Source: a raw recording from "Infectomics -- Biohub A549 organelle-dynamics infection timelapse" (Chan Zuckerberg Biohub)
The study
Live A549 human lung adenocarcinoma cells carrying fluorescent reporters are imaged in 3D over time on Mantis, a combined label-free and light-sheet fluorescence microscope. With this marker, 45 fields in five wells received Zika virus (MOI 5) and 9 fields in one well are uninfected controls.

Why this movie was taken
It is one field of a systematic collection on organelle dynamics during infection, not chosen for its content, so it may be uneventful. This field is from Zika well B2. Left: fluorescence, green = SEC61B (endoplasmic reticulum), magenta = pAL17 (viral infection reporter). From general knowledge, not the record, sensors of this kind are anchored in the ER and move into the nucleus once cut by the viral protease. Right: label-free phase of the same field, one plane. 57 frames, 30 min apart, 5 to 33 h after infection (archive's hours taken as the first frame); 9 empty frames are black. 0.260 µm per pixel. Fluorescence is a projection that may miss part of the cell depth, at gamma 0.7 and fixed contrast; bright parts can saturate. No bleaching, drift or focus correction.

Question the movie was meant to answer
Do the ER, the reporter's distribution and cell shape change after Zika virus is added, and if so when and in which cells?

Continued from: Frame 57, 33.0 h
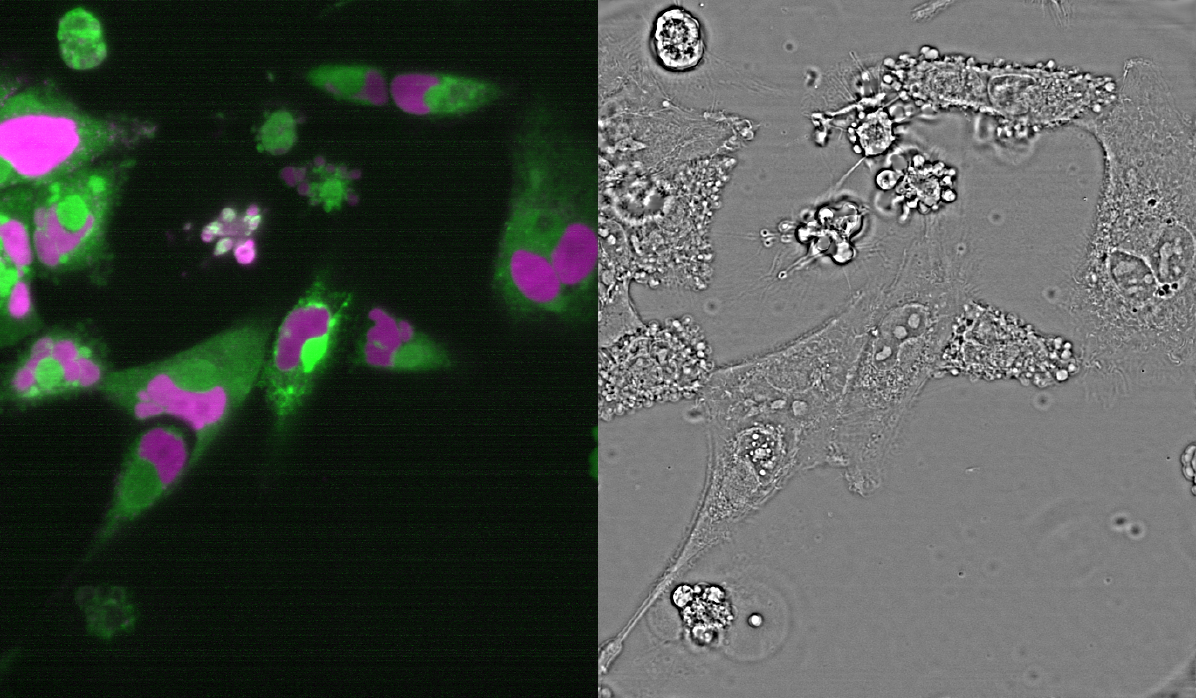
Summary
SEC61B marks the ER. pAL17, if it is the usual sensor, leaves the ER for the nucleus once the Zika protease cuts it. At 5 h the cells form a cohesive island with spread ER networks and mostly cytoplasmic pAL17. Nuclear pAL17 hints at a rise in a few cells by 8.5 h, climbs clearly in some by 11 h, against a general dimming, and fills most nuclei by 20 h. Meanwhile the ER gathers into compact juxtanuclear masses, mainly from 13 to 20 h, beside nuclei that bend or lobe, as expected if the virus is building replication membranes (PMC10754076). Cells still crawl and divide: two reporter-positive cells rounded at 11.0 and 16.0 to 16.5 h, and their daughters regained nuclear pAL17. Deaths begin at 21.0 h and recur at 23.0, 25.0, 26.5 and 32 to 33 h, about eight in all. Most are abrupt, blebbing collapses resembling apoptosis; one follows hours of vacuolation. The island breaks into separated cells, but several survivors keep intact, pAL17-filled nuclei at 33 h.

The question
Yes, all three features change. pAL17 moves to nuclei asynchronously: compare 5, 11 and 20 h, with the lower-edge pair, tip cell and a SEC61B-bright neighbour early and the first division's daughters late. ER compaction follows or overlaps this in most followed cells (13 to 25 h), although one cell near the tip instead formed scattered globules. Shape changes come later: retraction and loss of contacts from about 23 h, and death from 21 h (25 and 33 h frames). Uninfected fields in the same experiment keep pAL17 mostly cytoplasmic and the ER spread, and grow toward confluence without a run of deaths; a field from another Zika well repeats the nuclear pAL17, ER masses, vacuoles and deaths. Infection is therefore the likely cause. The control fields come from one well and partly overlap, and there is no uncut reporter or viral antigen stain, so which change in which cell is directly viral remains open.

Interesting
1. Reporter-positive cells complete mitosis (11.0 to 12.0 h and 16.0 to 17.5 h), so protease activity need not block division. Their daughters' nuclei then lobe beside ER masses, but uninfected cells also have lobed nuclei without such masses, so ER packing is only one possible cause. The divisions are certain, the mechanism is not. Test: compare nuclear shape in daughters with and without ER masses in infected and control wells, staining NS3, lamin and microtubules.

2. One notched nucleus spills pAL17 into the cytoplasm at 25.0 h with little change in the cell's total, refills by 25.5 h and later carries small lobes. The envelope probably ruptured and was repaired; ER pressure may be the cause. Confidence is moderate, from one cell. Test: image cGAS or BAF recruitment with an independent nuclear reporter every minute.

3. Reporter and ER state do not predict death: cells with modest nuclear pAL17 and no compact mass die at 21 and 23 h, strongly positive cells with compact ER persist to 33 h, and sisters from one division can differ. Stress signalling or lost attachment may set the timing. Confidence is low, with few cells. Test: track many cells with caspase and ER-stress reporters, with and without caspase inhibitors.

